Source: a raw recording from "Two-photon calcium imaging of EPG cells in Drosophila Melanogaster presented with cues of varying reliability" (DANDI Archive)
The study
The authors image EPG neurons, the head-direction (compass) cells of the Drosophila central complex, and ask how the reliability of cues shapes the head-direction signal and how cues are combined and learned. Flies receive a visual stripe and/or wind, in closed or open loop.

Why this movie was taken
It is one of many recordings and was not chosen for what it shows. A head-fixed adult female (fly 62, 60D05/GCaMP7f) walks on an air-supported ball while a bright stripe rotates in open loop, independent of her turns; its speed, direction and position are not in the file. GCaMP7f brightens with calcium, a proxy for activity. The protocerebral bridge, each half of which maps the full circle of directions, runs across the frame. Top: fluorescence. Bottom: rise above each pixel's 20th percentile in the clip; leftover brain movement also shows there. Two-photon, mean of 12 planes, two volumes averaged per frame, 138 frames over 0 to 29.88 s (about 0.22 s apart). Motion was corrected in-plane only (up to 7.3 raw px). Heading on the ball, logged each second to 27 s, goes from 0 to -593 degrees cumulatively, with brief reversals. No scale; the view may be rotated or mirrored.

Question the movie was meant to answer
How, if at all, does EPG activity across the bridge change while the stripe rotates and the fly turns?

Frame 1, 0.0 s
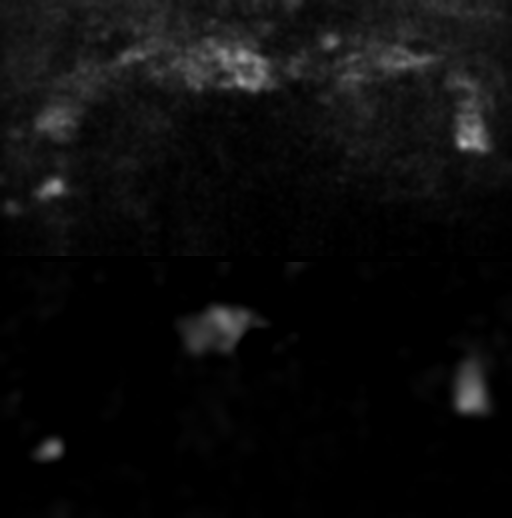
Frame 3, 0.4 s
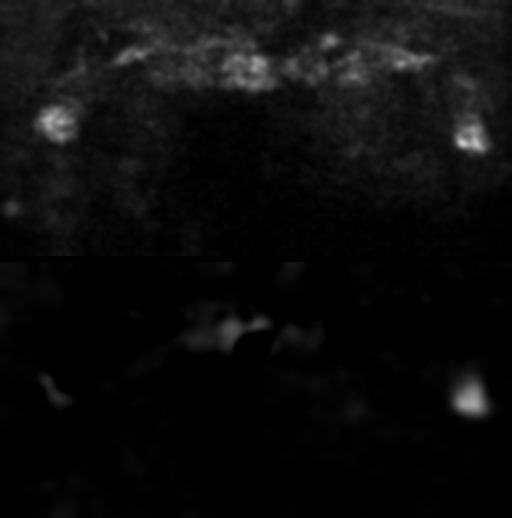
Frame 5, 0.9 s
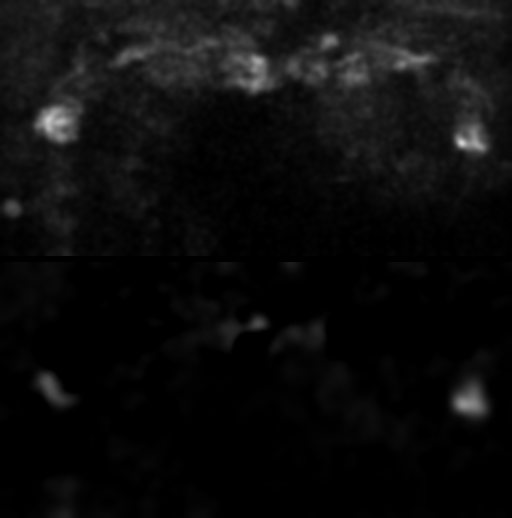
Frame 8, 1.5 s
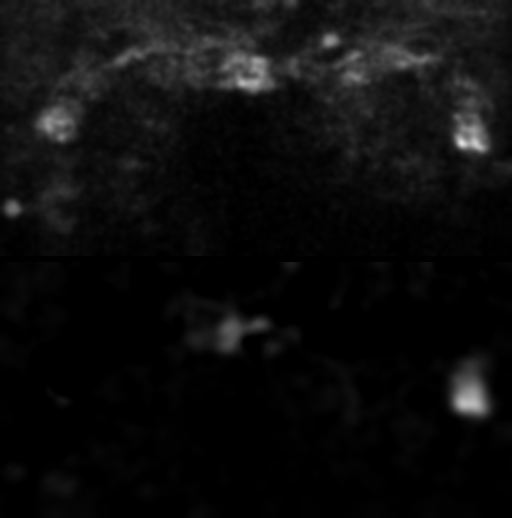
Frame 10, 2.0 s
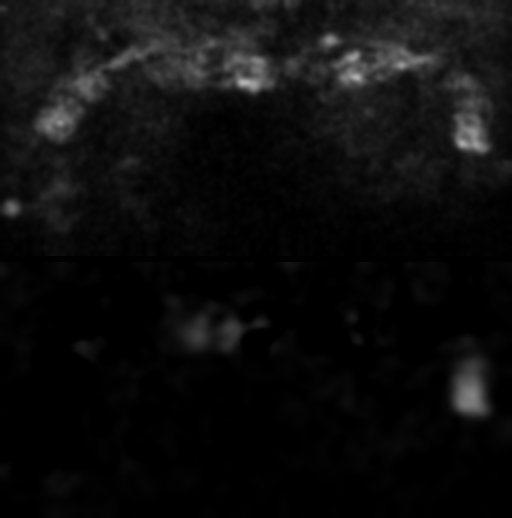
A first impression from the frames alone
The bump swings about every 2 s but rarely circles the ring, as if tugged by a stripe too fast to follow. The frames and notes show matched alternation in both bridge halves at about 0.5 per second. Most beats move the bump by one or two glomeruli and bring it back; only 7.4-9.2 s looks like a full circuit. From other work, visual ring neurons can place the bump and PEN input can shift it. Inference: each stripe pass pulls the bump, but inertia in the ring attractor prevents full capture, giving phase-slip or libration rather than tracking. The stripe trace is absent and heading was logged once a second, so turning in time with the stripe could also produce the beat.

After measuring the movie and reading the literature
Fly compass bump beats at the stripe's speed
In a fly watching a stripe that probably spins once every two seconds, the brain's compass signal swings back and forth at that pace, mostly without completing the circle, and the fly's own logged turning is too small to explain it.

What cannot be tested comes first. The stripe's position is not in the file, no darkness movie was available, and the only same-fly comparison of speeds goes against the idea that a slower stripe restores full circuits: fly 62 at about 94 degrees per second still mostly failed to circle (median 1 of 7 cycles), and the pull model failed there.

What is seen is a beat. Each glomerulus of the bridge brightens about every 1.94 s together with its partner in the other half (r up to 0.96), while its neighbour alternates. Fifteen beats keep regular time, and in-plane shifts, background and a nearby cell body show no such line. Plane averaging hides z movement, but matched antiphase change in both halves argues against it.

The beat very probably marks the stripe. Five of five open-loop movies (four flies) have a line, at 31, 94-95 or 184-186 degrees per second, close to 30, 90 and 180 in the Methods' list; one of five, fly 62's second movie, is weak, and the single closed-loop movie has none. The match was made afterwards and runs 2-5% high.

Self-motion is unlikely to be the main cause. A swing of this size at unit gain needs a heading alternation of at least 41 degrees (SD); the log shows 8. Some turning at the stripe rate is present (p = 0.044 here) and may contribute.

Most cycles are swings, of about 130 degrees. 'Only one circuit' is not secure: 27 decoders gave a median of 2 and a range of 0 to 5 of 15, and none of the cycles won more than 60% of them. The same decoder reads compressed slower recordings as rotation (4/7 and 2/2 cycles).

The mechanism is untested. A pull toward the stripe explains 32% of bump velocity, against at most 5% at wrong frequencies, with a strength of 151 degrees per second, below the 186 needed to lock. Of three swing-dominated movies it fits one clearly, one barely and one not at all. Circuits dominate in flies 30 and 68, at 31 and 95 degrees per second, but speed is confounded with fly. Bump strength also varies at the stripe rate, which favours summation of a held and a visual bump, or a stripe effective over part of its path.

The nearest paper opened is the source, which assigns this speed series to Extended Data Fig. 7, not visible to me. PMC9729112 rotated a bar at about 18 degrees per second. What may be new is the swing without capture at a fast stripe, a modest extension.

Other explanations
1. The fly turns in time with the stripe and self-motion moves the bump: ~4% as main cause. A +/-65 deg swing at unit gain needs a 1-s heading alternation SD of at least 41 deg; the log shows 8.1, fitted amplitude 7 deg (fly 66: at least 31.9 needed, 10.4 seen). Assumes instantaneous log values and gain near 1. Against my reading: some stripe-rate turning is present (main p = 0.044; fly 66 p = 0.002, both tested at an aliased frequency; fly 30 R2 0.80, p < 0.001), not detected in fly 68 or fly 62's second movie (p 0.22, 0.11).
2. Summation of a held bump and a weaker visual bump going round: ~28%. For: strength modulated at the stripe rate. Against: a purely rotating part should appear in one direction only, but +f is 0.254 and -f 0.123, noise 0.012; uneven glomeruli could cause that, and circuit-dominated fly 68 shows a similar mix. Not simulated.
3. Stripe effective for only part of its turn (blind rear field or uneven ER map), bump relaxing between: ~22%. An earlier study excluded cue positions 150-210 deg as unseen. This arena spans 360 deg, with one upper-row panel removed on the fly's right. Needs the stripe trace.
4. Movement or averaging artefact: <2% for the beat, z untested.
5. Intrinsic rhythm: ~2%; frequency differs between movies, including two of the same fly.
6. Indicator blur of full rotations: ~3%; controls still read as circuits (4/7, 2/2).
(2, 3 and 6 are sub-cases of a stripe-driven beat.)

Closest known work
Nearest opened: PMC12321575 (opened, read in parts), the source. Same: EPG bump under this rotating stripe at seven speeds, visual pull competing with self-motion in a ring-attractor model. Left as possibly new: swings that mostly fail to circle, and only if Extended Data Fig. 7 does not show them. PMC9729112 (opened, passages): EPG jGCaMP7f imaging with a bar rotated in open loop at ~18 deg/s, coupling as mutual information; about ten times slower, no slip in passages seen. PMC11365315 (opened, passages): ring-attractor model of cue conflict and gain; a model, no slip at fast cues in passages seen. PMC5440168 (abstract only): velocity-tuned neurons that shift the bump. PMC4704792, PMC6320684 and PMC7753972 could not be opened. A maximum trackable speed for attractor bumps is recalled theory, not checked.

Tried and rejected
Vector-average decoding, noisy with uneven glomeruli; replaced by template and Viterbi decoding (18) and 27 settings (20). Directional index by position, confounded by uneven glomeruli (14). Per-cycle yaw vs bump advance: r = 0.01 (21), and 1-s bump vs heading velocity r = -0.07, against -0.62 in the closed-loop movie (18): no self-motion drift detected here. Pull strength across movies dropped: fit degenerate when locked, sign contradictory in fly 68 (26).

